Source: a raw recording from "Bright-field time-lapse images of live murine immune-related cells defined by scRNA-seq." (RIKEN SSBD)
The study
The depositors filmed single live mouse cells in bright field (Nikon Ti2-E, 20x objective), then isolated each with an automated cell picker and assigned its type by single-cell RNA sequencing. One set covers three cell lines (T cell, leukemia, hematopoietic progenitor); the other covers primary CD4+ T, CD8+ T and B cells.

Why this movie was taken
It is one recording of many in a collection linking label-free images to sequenced cell type, and was not chosen for any event. It shows one cell typed as the leukemia line, imaged in a mixture of the three lines (inferred from the file name). No treatment, stimulus or control is recorded; medium, temperature and substrate are unknown. Greyscale transmitted light, one focal plane, no reporter: brightness is optical contrast and depends on focus. 30 frames, 1 min apart, 0 to 29 min. The field is a 32 x 32 µm crop, enlarged 4x (0.08 µm per pixel as shown), with fixed contrast and no frames dropped or averaged. The crop appears re-centred on the cell in each frame (inferred), so travel cannot be measured from its position. Any other cell in view is of unknown type.

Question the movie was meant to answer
No specific question is recorded; what do the cell's shape, outline and internal texture look like over 29 min, and do they change?

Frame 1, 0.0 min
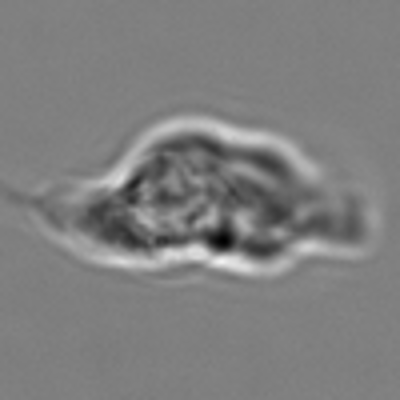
This is a single living mouse leukemia cell, a blood-lineage cell growing outside tissue, and its shape reflects the balance between its actin cortex and its grip on the substrate. In migrating leukocytes generally, actin polymerisation pushes out a front, while myosin II squeezes the cortex and pulls in the rear; without adhesion or polarity, such cells usually round up. No stimulus is recorded, so the movie probes the cell's spontaneous behaviour: whether its outline and interior hold steady or remodel over 29 minutes. The contrast is purely optical, so no molecule is identified directly.

The cell is already strongly polarised and probably attached, stretching about 27 µm long against roughly 11 µm wide. One end tapers into a thin thread running out of view, which could be a retraction fibre anchoring a trailing tail. The opposite end extends a blunt, low-contrast lobe, probably a thin protrusion; one frame cannot show which end leads. The thick central body holds a rounded, mottled region that is probably the nucleus, with cytoplasm drawn out to either side. A compact dark spot near one flank may be a dense vesicle or lipid droplet, or a focus effect. The continuous outline, without obvious blebbing, suggests an intact cell.

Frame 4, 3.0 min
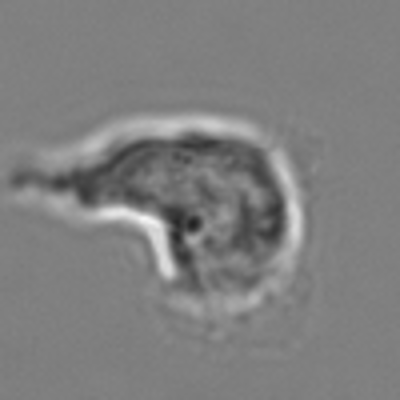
The leukemia cell is steering: it keeps its tail and builds a new front off to one side, bending its long axis almost at a right angle within three minutes. The order of events points to protrusion rather than passive folding. By 1 min the blunt lobe has given way to a broad end edged by a faint lamella, and a thin sheet appears along one flank, with a small granule in it. By 2 min a thin fan spreads around the front toward that flank, and by 3 min the thick body has filled much of this region, leaving a comma-shaped cell with a sharp inner bend. Actin polymerisation probably drives the sheet, with cortical contraction pushing cytoplasm in behind it.

The body does not yet follow this front. Relative to the faint fixed background texture it darts about 13 µm away from its thread by 1 min, returns about 15 µm by 2 min and gains another 5 µm toward the thread by 3 min. A stretched, anchored tail hauling the body back would explain this, and the now knobbly tail fits that; a tapered end that actually leads remains possible. The dark spot beside the bend may be the earlier granule, but one-minute gaps prevent certain tracking.

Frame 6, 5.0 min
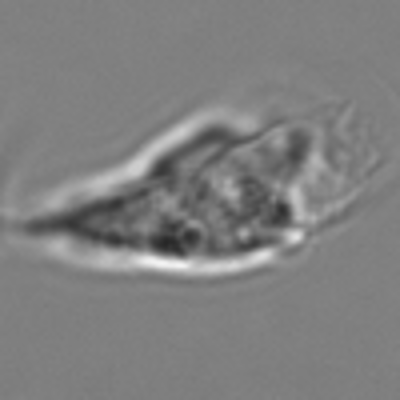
The leukemia cell abandons its sideways turn and shifts protrusion to the opposite flank, while its body is drawn toward its tail. By 4 min the thick body has withdrawn from the side lobe and straightened. Only a faint, ruffled sheet remains there, while a smooth, thin lobe reaches out on the other side. By 5 min the old sheet is gone and granular cytoplasm has entered the base of the new front, now a flat lamella crossed by fine ridges, probably ruffles or actin bundles.

Two protrusions coexisting before one wins suggests competition; in neutrophils, protrusion raises membrane tension, which suppresses secondary fronts (PMC4900667). Uneven adhesion could also decide it. Neither lamella carries the cell with it: over these two minutes the body moves about 6-7 µm toward the tapered end, away from both. Contraction along an anchored tail probably does this, and the tail's swellings at 4 min, gone by 5 min, fit material being drawn in. The tapered end could instead be leading. A similar dense granule stays in the mid-body; its new ring may be only a focus change.

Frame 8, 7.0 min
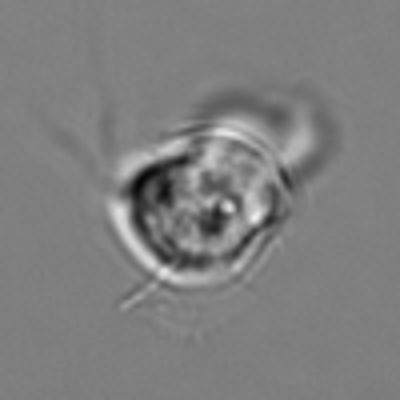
The leukemia cell rounds up against its own tail attachment. By 6 min the ridged lamella has collapsed to a ragged edge with one curled flap, probably a lifted ruffle. The tail has thinned to a neck ending in a dense knob, and the body has swollen into a smooth oval. By 7 min the cell has drawn in from nearly 30 µm long to a body about 14 µm across, leaving only a small point where the tail joined.

The body travels about 8 µm toward the tail in these two minutes, while the tail end stays within about 1 µm of one place from 6 to 7 min. The rear is therefore held and the body is pulled up to it, which favours cortical contraction on an intact tether over detachment; in neutrophils, rear retraction needs RhoA and myosin (PMC3808352). A faint thread, seen at 6 and 7 min, runs off beside this spot without moving on the dish, and a second joins it at 7 min.

The cell is not quiescent: a straight spike, either a filopodium or a retraction fibre, and a faint thin sheet extend from one flank. A blurred lobe opposite lies out of focus, perhaps a raised ruffle or bleb, though a neighbouring object is possible.

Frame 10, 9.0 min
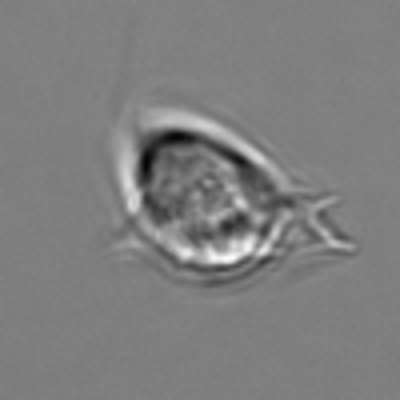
The leukemia cell breaks its rounded state and begins to repolarise, so the rounding at 7 min was a pause between shapes, with no sign of damage. By 8 min the body is an oval that sends two or more finger-like processes from one end, roughly opposite where the old tail joined. By 9 min the body tapers toward that end into a teardrop, and thin, forked ridges reach about 6 µm beyond it, with a faint sheet along the adjoining flank.

Renewed actin assembly could drive these processes, and the ridges may be folds or bundles in a thin lamella. The body, however, shifts about 4 µm away from them in these two minutes, so fibres drawn out under tension on a trailing side are at least as likely. The thread beside the old tail attachment keeps its place on the dish and still meets the cell there, so the attachment has probably survived the rounding.

The blurred lobe of 7 min splits into two by 8 min and is gone by 9 min, which favours short-lived raised ruffles or blebs over a neighbouring object. The straight spike has also gone by 8 min. The softer internal texture probably reflects focus as the cell tilts or flattens.

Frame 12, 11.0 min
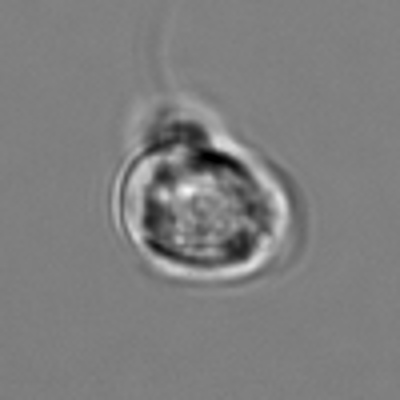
The leukemia cell polarises fully and loses that polarity again within two minutes, so the repolarisation at 9 min did not last either. By 10 min the forked ridges are gone. The body has stretched to nearly 20 µm, with a blunt, smooth trunk about 5 µm wide at one end and blurred, ragged folds, probably raised ruffles, at the other. Streaks in the cytoplasm run toward the trunk, as expected if contraction is squeezing material along the cell. By 11 min the folds have vanished and the trunk has shortened to a dense knob on a smooth, rounded body, leaving only a faint thin rim along one flank.

The trunk forms within about 3 µm of where the old tail was held at 7 min, and the same faint thread leaves it at 10 and 11 min. The cell has therefore probably pivoted around one attachment and kept its rear, and its centre has moved only about 2 µm in these two minutes. This supports a uropod-like rear on a retraction fibre. Repeated rounding suggests that cortical contraction periodically overwhelms front assembly while this one attachment holds; loss of other weak contacts remains possible.

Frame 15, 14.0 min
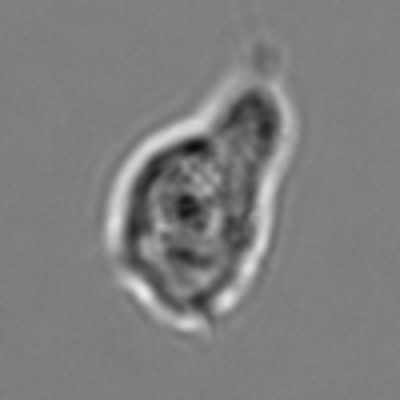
The leukemia cell leaves its rounded state by extending a front opposite its tail and then moves into it, stretching its held rear behind. By 12 min a finger about 6 µm long and a granular, ruffled sheet emerge opposite the tapered tail. By 13 min they have given way to a broad lobe with thick dark folds, while the tail side has broadened into a flattened edge. By 14 min the lobe is gone as a separate structure, leaving a small point, and a blunt trunk about 5 µm wide extends from the side where the threads lay.

The body stays within about 2 µm until 13 min, then moves about 9-10 µm toward the lobe's side by 14 min, whereas the trunk's tip and the blurred knob beyond it remain near the old attachment. The trunk is thus probably the rear drawn out by the departing body, and the lobe was filled, at least partly, by advancing cytoplasm. Actin assembly probably built the finger and lobe; the knob fits a uropod with tail remnants. The compact dark spot returns inside the rounded, probably nuclear region, so it could be a nucleolus instead of the granule I proposed; focus leaves this open.

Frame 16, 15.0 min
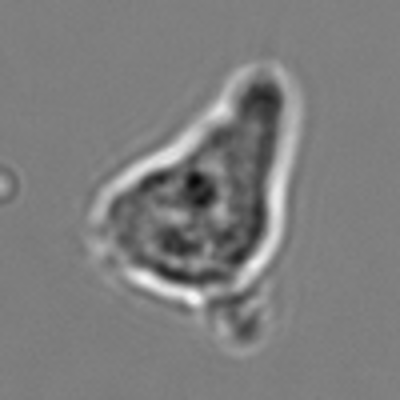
The leukemia cell travels directly away from its tail and strengthens its front-rear asymmetry: the oval body with an attached trunk becomes a wedge, broad at one end and tapering smoothly into the trunk. The body moves about 9 µm in this minute and the trunk's tip follows by a similar distance, so the rear attachment has let go, slid or stretched a fibre behind it. The broad end widens from about 12 to 15 µm while overall length stays near 19 µm, so cytoplasm has probably shifted forward, perhaps through contraction along the concave flank between body and trunk.

Beside the small point left at 14 min, the broad end pushes out a blurred lobe about 4 µm long. A faint ragged rim breaks the outline at the opposite corner of that end. Two protrusive sites along one edge fit renewed front assembly opposite a uropod-like trunk, although the lobe could be a raised ruffle or a bleb. The knob beyond the trunk has gone from view, as expected if it was left behind at the old attachment, though retraction or shedding is possible.

The dark central spot now resolves as two adjoining bodies, which fits either paired nucleoli or clustered granules.

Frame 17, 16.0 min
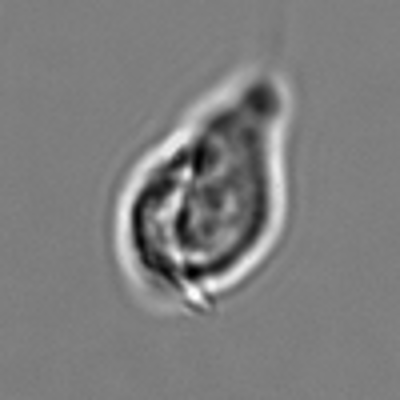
The leukemia cell contracts its broad front, so the asymmetry that strengthened at 15 min lasted about a minute as a wedge, although the front-rear axis itself survives. The body narrows to about 11 µm and becomes a smooth teardrop, the blurred lobe disappears, and the trunk shortens to a dense knob. A faint thread again leaves the knob, supporting a uropod-like rear with a retraction fibre.

A sharp seam now runs lengthwise over the body and continues past the front margin as a short, stiff-looking spike. That continuity favours a surface fold, probably membrane from the collapsing corner buckled or swept back as a ruffle. A groove between nucleus and cytoplasm could look similar but would not readily explain the spike. Beside it, a faint rim suggests that some thin protrusion remains.

The paired dark bodies are no longer distinguishable; the dark streak at the seam's tail-side end may be one of them or part of the fold.

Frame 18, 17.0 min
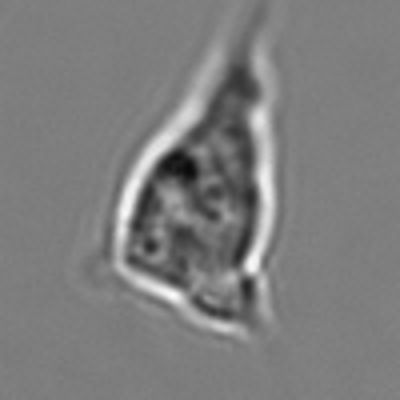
The leukemia cell re-extends, mainly at its front, so the contraction at 16 min was another brief phase and the front-rear axis came through it intact. The body reaches about 21 µm from roughly 16 µm while staying 10-11 µm wide. Without a large volume change, the cell has probably become flatter, which also fits the more evenly resolved granules inside.

The front is now an oblique edge ending in a pointed, pale lobe with a dark inner rim, probably a new actin-driven protrusion, and it reaches about 5 µm farther along the dish. A very faint sheet lies off the opposite corner. The dense tail end has stayed within about 1 µm of its place, and the body centre has advanced only about 2 µm. The rear knob has been drawn into a smooth taper, continuing as a blurred strand out of view, thicker than the earlier thread. An anchored tail stretched by forward pull explains this well.

The seam and spike are gone, which favours a temporary surface fold over a nuclear boundary. The dark patch near its former tail-side end could be a remnant fold or clustered granules.

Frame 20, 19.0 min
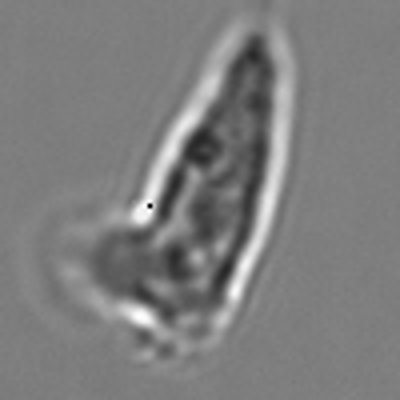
The leukemia cell replaces its pointed front with a ragged sheet, then squeezes out a smooth side lobe while keeping the same tail, so its rear is now more stable than its front. By 18 min the point is gone, the body is a teardrop about 18 µm long and 13 µm wide, and a granular fringe, probably actin-driven ruffles, extends about 3 µm from the front. By 19 min only a remnant remains, and the body has stretched to about 24 µm and narrowed.

A pale, granule-free lobe now bulges 4-5 µm from the front flank, where the outline had already faded at 18 min. Contraction of the narrowing body probably pushed fluid cytoplasm through a weak patch of cortex, making a bleb-like protrusion. A broad lamellar lobe lifted off the substrate could look similar, since it lies out of focus.

The dark flank patch persists and now looks ring-shaped, favouring a vesicle or granule cluster over a remnant fold.

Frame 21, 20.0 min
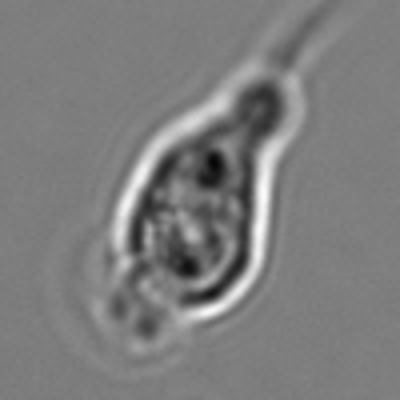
The leukemia cell pours into its side lobe: the body moves about 8 µm toward the flank where the lobe emerged, so that lobe proved a working front. The narrow wedge becomes a pear-shaped body, about 11 µm across its smooth part, that now occupies the ground the lobe covered at 19 min. The flank outline has re-formed because the body has arrived there. A bleb that fills with cytoplasm and a spreading lamella would both give this result. A ragged tuft with two dark spots remains at the leading corner, probably ruffles or crumpled membrane, so protrusive activity has not stopped.

At the rear, the tail end has finally followed, moving about 10 µm, and cytoplasm has gathered into a knob about 3.5 µm wide. A blurred strand runs from it out of view, back toward ground the cell occupied earlier. This strengthens the uropod reading: rear contraction probably pulled the tail up while a retraction fibre lengthened behind it.

The dark body formerly against the flank now lies deeper inside and looks more compact, favouring a mobile vesicle or granule cluster over a surface fold; cell rotation or focus could contribute.

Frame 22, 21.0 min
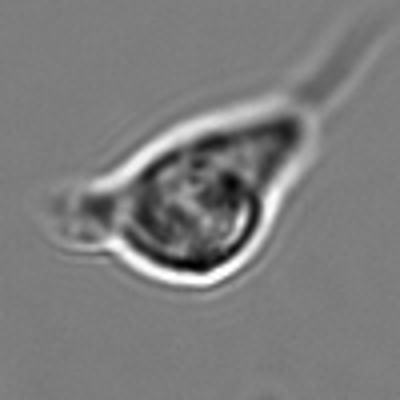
The leukemia cell turns its tuft into an organised protrusion and keeps moving to the side it began moving toward at 20 min, gaining about 6 µm in this minute. A short neck now carries a textured, pale-edged lobe about 6 µm long on the leading side. Body, neck and lobe no longer line up with the tail, so the front has swung by roughly 50-60° and the strand by only about 10°. That bend favours local front building over whole-cell rotation. The lobe's internal folds fit actin-driven ruffles better than a smooth bleb, although blebbing could have started it.

The rear knob has flattened into a broad wedge and has been drawn along by only 3-4 µm. Its strand, now blurred and wider, still leaves the field and points back to the same ground behind the cell as at 20 min, consistent with a retraction fibre lengthening under tension, though focus affects its apparent width.

The body has rounded to about 11 µm. Its dark margin curls inward where the wedge begins, probably the nuclear edge or a surface fold, and the compact dark body lies just beside it. That position still allows a granule or a nucleolus.

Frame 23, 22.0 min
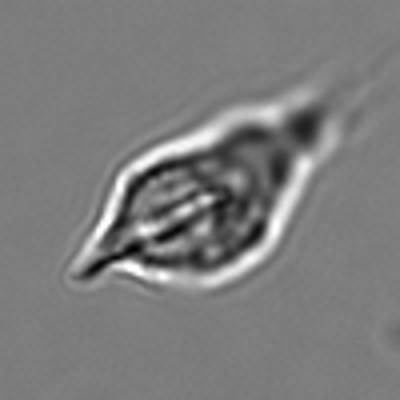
The leukemia cell runs forward about 12 µm in a minute and pulls its strand out behind it. The movement is away from the tail and broadly toward the side of the 21 min lobe, so that turn led to real travel, and the cell has straightened by swinging its rear into line. The neck and textured lobe are gone. A stiff, dense spike about 5 µm long leads instead, pointing nearly along the direction of travel, and the body is now a spindle about 10 µm wide.

The spike continues inward as a sharp double-edged seam, ending in a hook at mid-body. A seam and spike were also paired at 16 min. A surface fold remains plausible, as the lobe's membrane could have been swept back into a ridge while the body moved under it; an actin bundle rooted deep in the body, or a groove in the nucleus, is also possible.

At the rear, a dense, blurred knob has re-formed and the strand beyond it is fainter. With the tail end some 10 µm farther along, a thinned, stretched tether is likely, though focus may add to it. The compact dark body is no longer separable; the hook lies near its former position.

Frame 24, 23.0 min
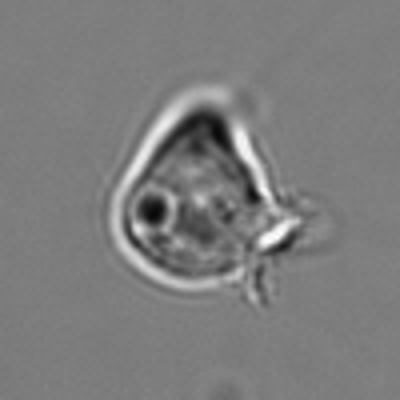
The leukemia cell is thrown back about 14 µm in one minute, reversing the advance it made at 22 min, and rounds up as it goes. From about 23 µm long it has shortened to a rounded triangle about 15 µm by 12 µm, now lying at and beyond the place its tail end held a minute earlier. The motion is broadly toward the side its strand came from, and a faint trace of strand still leaves the blurred apex. Recoil on a stretched tether, with cortical contraction, therefore explains it best. An active reversal is possible too, because ragged sheets and a thick fold, probably actin-driven ruffles, now spread from the corner on that same side. Passive drift looks less likely: a blurred particle nearby has not moved on the dish.

The spike and seam are gone and the former front is smooth, which again favours a temporary surface structure. The knob has shrunk into the apex with a faint smudge beside it, as expected if the tail was pulled in.

A dark, round body about 2.5 µm across, with a bright ring, appears beside the quiet margin. It could be a vacuole, perhaps a macropinosome sealed from the collapsing fold, but a refocused droplet or an upright fold seen end-on would look similar.

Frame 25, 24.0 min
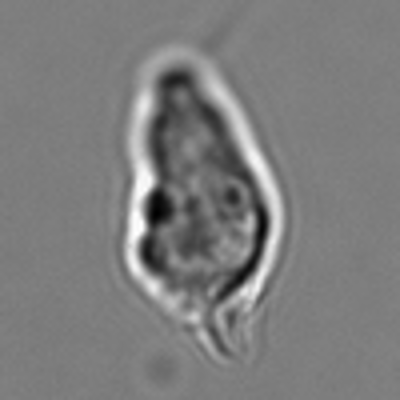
The leukemia cell restores its front-rear axis while moving about 5 µm farther toward the flank that ruffled at 23 min, so that flank was on its leading side even though its ruffles were brief. The ruffled sheets and thick fold have left their corner, and two finger-like processes about 3-4 µm long now point roughly away from the tail. The body has stretched from about 15 to 21 µm without narrowing much, probably through flattening and cytoplasm moving into the tail-side apex, now a blunt trunk. A faint strand beyond the trunk still leaves the field.

One process continues into a dark crease along the flank that ruffled. This third pairing of crease and spike fits membrane folding back, though an actin bundle remains possible.

The dark round body persists on the same flank as before, now against the margin with a second dark bulge beside it. Persistence fits a vacuole or droplet, but the scalloped outline keeps surface folds or small blebs possible. A smaller ringed body opposite may be the earlier granule. A blurred spot outside the cell keeps its place on the dish, so it is probably a resting particle.

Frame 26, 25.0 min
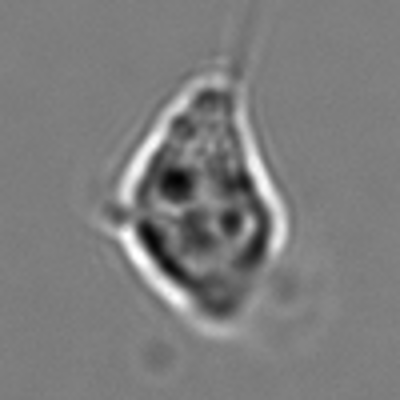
The leukemia cell keeps its rear tethered while rebuilding its front, so its axis survives another change of protrusions. It barely travels this minute, moving about 2 µm. The two finger-like processes have gone, leaving a blunt lobe with a very faint, blurred sheet off one corner, probably thin lamella partly lifted out of focus. The body has widened to about 12 µm at similar length, and a small knob with a faint fringe now sticks out of the flank that was scalloped. This knob could be a new protrusion or a remnant fold.

At the rear, the blunt trunk has become a tapered apex joined directly to a straighter strand that leaves the field. This supports a tether under tension, though sharper focus contributes.

The dark round body, about 2.5 µm across, now lies clear of the margin, so a vacuole or droplet inside the cell is likelier than a fold or bleb. The smaller ringed body also persists, favouring a real organelle. Finer granules and ringed bodies in the tail suggest that cytoplasm, and probably vesicles, fill it.

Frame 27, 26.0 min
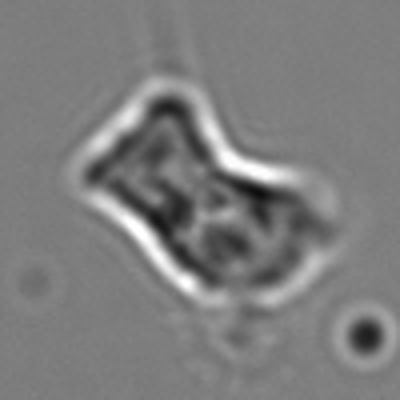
The leukemia cell steers its front sideways and travels with it, covering about 11 µm in this minute. The tapered body of 25 min is now bent, with one strongly concave flank, a waist about 8-9 µm wide and a main axis swung by roughly 45°. A blurred, ragged lobe and a separate granular tuft break the front outline on the leading side, probably actin-driven ruffles competing for the lead. The body has moved toward the side where a faint, blurred sheet lay at 25 min, so that sheet probably marked the coming front.

The rear has squared off into two corners. One still meets a faint strand and has been dragged forward by about 9 µm; the other lies near the former flank knob and may be a second attachment pulled taut. Contraction at the waist probably pushes cytoplasm toward the new front.

The large dark body has given way to a smaller, irregular mark. A droplet or vacuole could have moved out of focus, but a refocused fold regains ground. A similar-sized dark sphere now lies outside, on ground that was out of view until the cell moved; a separate particle is likelier than expulsion. The older blurred particle is still in its place.

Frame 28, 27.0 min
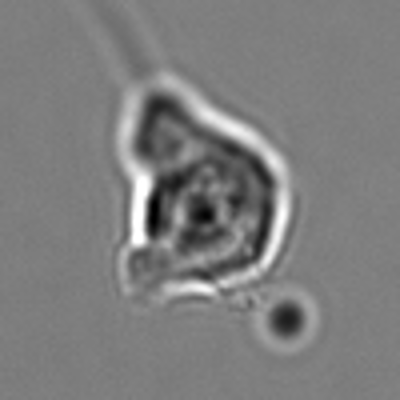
The leukemia cell keeps travelling toward the side it turned to at 26 min, moving about 6 µm more. The outside sphere shifts by the same amount relative to the cell as the fixed background does, so it rests on the dish and the cell has come to it.

The rear follows, probably by contraction. The tail end has moved about as far as the body, the waist fills, and the corner I suggested was a second attachment has gone, so any grip there was released. The strand, now oblique and distinct, still joins the apex and leans back the way the cell came, probably drawn out as the body moved.

The body is about 12 µm wide, smooth at its former ragged front. A pale, fine-textured lobe bulges near the former tuft, beyond a taut, straight margin; it may be a ruffle or bleb. A speckled fringe now approaches the sphere, but contact is unproven. A compact dark body lies again in the rounded, probably nuclear region, keeping a nucleolus plausible.

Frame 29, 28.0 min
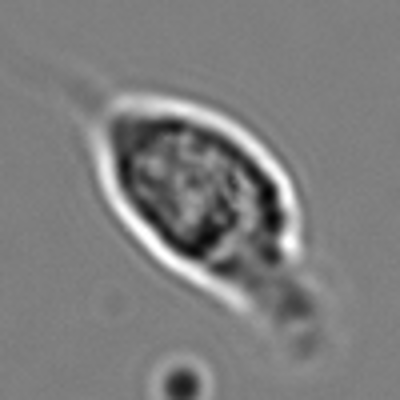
The leukemia cell realigns into one long front-rear axis and shifts about 10 µm, so the bent shape and side lobe of 27 min were another passing state. The taut margin has relaxed into a smooth curve, and the body is now an oval about 19 µm by 12 µm. A blurred, beaded process about 7 µm long extends from one end, opposite the tail. It is probably a ruffling protrusion lifted out of focus, although a narrow bleb chain could look similar. At the rear, the trunk has merged into the body and the fainter strand has swung by about 25-30°, yet still meets the apex.

The sphere has kept its place on the dish, so it is the cell that moved away and no lasting contact formed. The cell moved almost broadside to its new axis and did not follow the beaded process. A weakly attached body swinging on its tether would move like this, pulled by shifting contacts or pushed by the medium; a lateral protrusion missed between frames is also possible.

The compact dark body is no longer distinct. A dark band crosses the cell on the front side of the mottled region, perhaps the nuclear edge or a fold.

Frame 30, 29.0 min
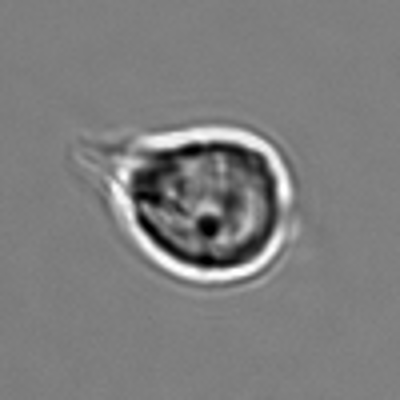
The leukemia cell ends the movie by pulling in both ends, rounding up and springing back about 9 µm toward the side its strand came from. The beaded front process has gone, leaving only a faint smudge at the margin, and the oval of about 19 µm is now a smooth body about 13 by 12 µm. The shift lies within about 10° of the strand's direction at 28 min, so contraction and recoil along a tether probably drive it, much as at 23 min.

On the former tail side, the strand that left the field is replaced by a forked tuft of fine threads about 4 µm long. These are probably retraction fibres from a shortened or released tether, although new protrusions could look similar.

A sharp dark body, about 2 µm across with a bright cap, reappears inside. Its return favours a vacuole or droplet moving through focus over a fold; a nucleolus remains possible. The outside sphere has left view because the cell moved back from it, and nothing shows uptake.

Over 29 minutes the intact cell repeatedly remade its shape: individual protrusions usually lasted about a minute, the rear was more persistent, and the cell covered roughly 170 µm of back-and-forth path to end only about 35 µm from its start.

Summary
This leukemia cell behaves like a weakly attached, spontaneously motile leukocyte that moves while dragging a tether. Actin assembly probably builds its fronts, while cortical contraction reshapes the body and pulls in its ends. The crop follows the cell, but faint fixed background texture, resting particles and a stationary thread let its travel be followed. It began polarised, about 27 µm long with a tapered tail (0 min). It tried fronts on opposite flanks (3 and 5 min), yet from 1 to 7 min its body moved toward its tapered end and rounded up there (about 14 µm across at 7 min). It pivoted around that attachment until 13 min, then left, moving about 20 µm by 16 min and drawing its rear out behind it. From 19 to 22 min it ran about 26 µm, following a side lobe (19 min) and a textured lobe (21 min), then sprang back about 14 µm at 23 min. It travelled on that way until 28 min, then recoiled about 9 µm and rounded to about 13 by 12 µm at 29 min. Its path was roughly 170 µm, its net displacement about 35 µm. A tail-side apex, usually with a strand, persisted through most changes.

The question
The movie answers clearly for shape and outline: both change repeatedly. The cell alternates between elongated forms (0, 19, 24 min) and compact ones (7, 11, 29 min), with a margin that is smooth, ragged, spiked or lobed. It answers only partly for internal texture. A mottled, probably nuclear region, granules and dark bodies recur, but focus, cell tilt and one-minute gaps prevent secure identification or tracking. The outline stays continuous, with no sign of lysis. Another leukemia-line cell from the same plate also alternates between elongated, spiked and rounded forms, whereas one from a different plate stays rounder and changes less, as does one T-line cell. Shape dynamics therefore vary within the line, and so few cells cannot show whether they distinguish it; single snapshots of this cell would differ greatly.

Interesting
1. The rear is held while fronts come and go. A thread stays at one place on the dish from 6 to 12 min, the tail end stays near it until 14 min, and the strand at 16-22 min points back to one spot the cell had occupied. Large backward shifts occur at 23 and 29 min, both broadly toward the strand's side. I am confident of the motion, fairly confident of a tether, and less sure that contraction and not passive swinging drives the recoil; the earliest steps (0-3 min) rest on background texture alone. Test with uncropped, faster imaging of actin and myosin reporters, on surfaces of different adhesiveness, and by cutting the strand.

2. Some short-lived fronts are productive. The lobe of 19 min is gone at 20 min because the body has moved into its place, and the cell also travelled to the side of the 21 min lobe. The fronts of 2-5 min, in contrast, did not move the cell their way. Adhesion under the front may decide which succeed; confidence in that cause is low. Test with adhesion markers or traction measurements.

3. A crease pairs with a front spike or process at 16, 22 and 24 min, and similar pairings appear in the other cell from this plate. Membrane may fold back as a ridge, but at 22 min the spike points along the direction of travel, so an actin bundle is equally possible. Test with membrane and actin labels in fast three-dimensional imaging.

4. A dark, round body appears at 23-25 min and a similar one at 29 min. It could be one vacuole or droplet moving through focus; confidence is low. Two outside particles, a blurred spot (21-26 min) and a sphere (26-28 min), are separate and stay still on the dish, so the sphere probably came into view as the cell approached and was not expelled. Test with lipid and fluid-uptake dyes plus focal stacks.

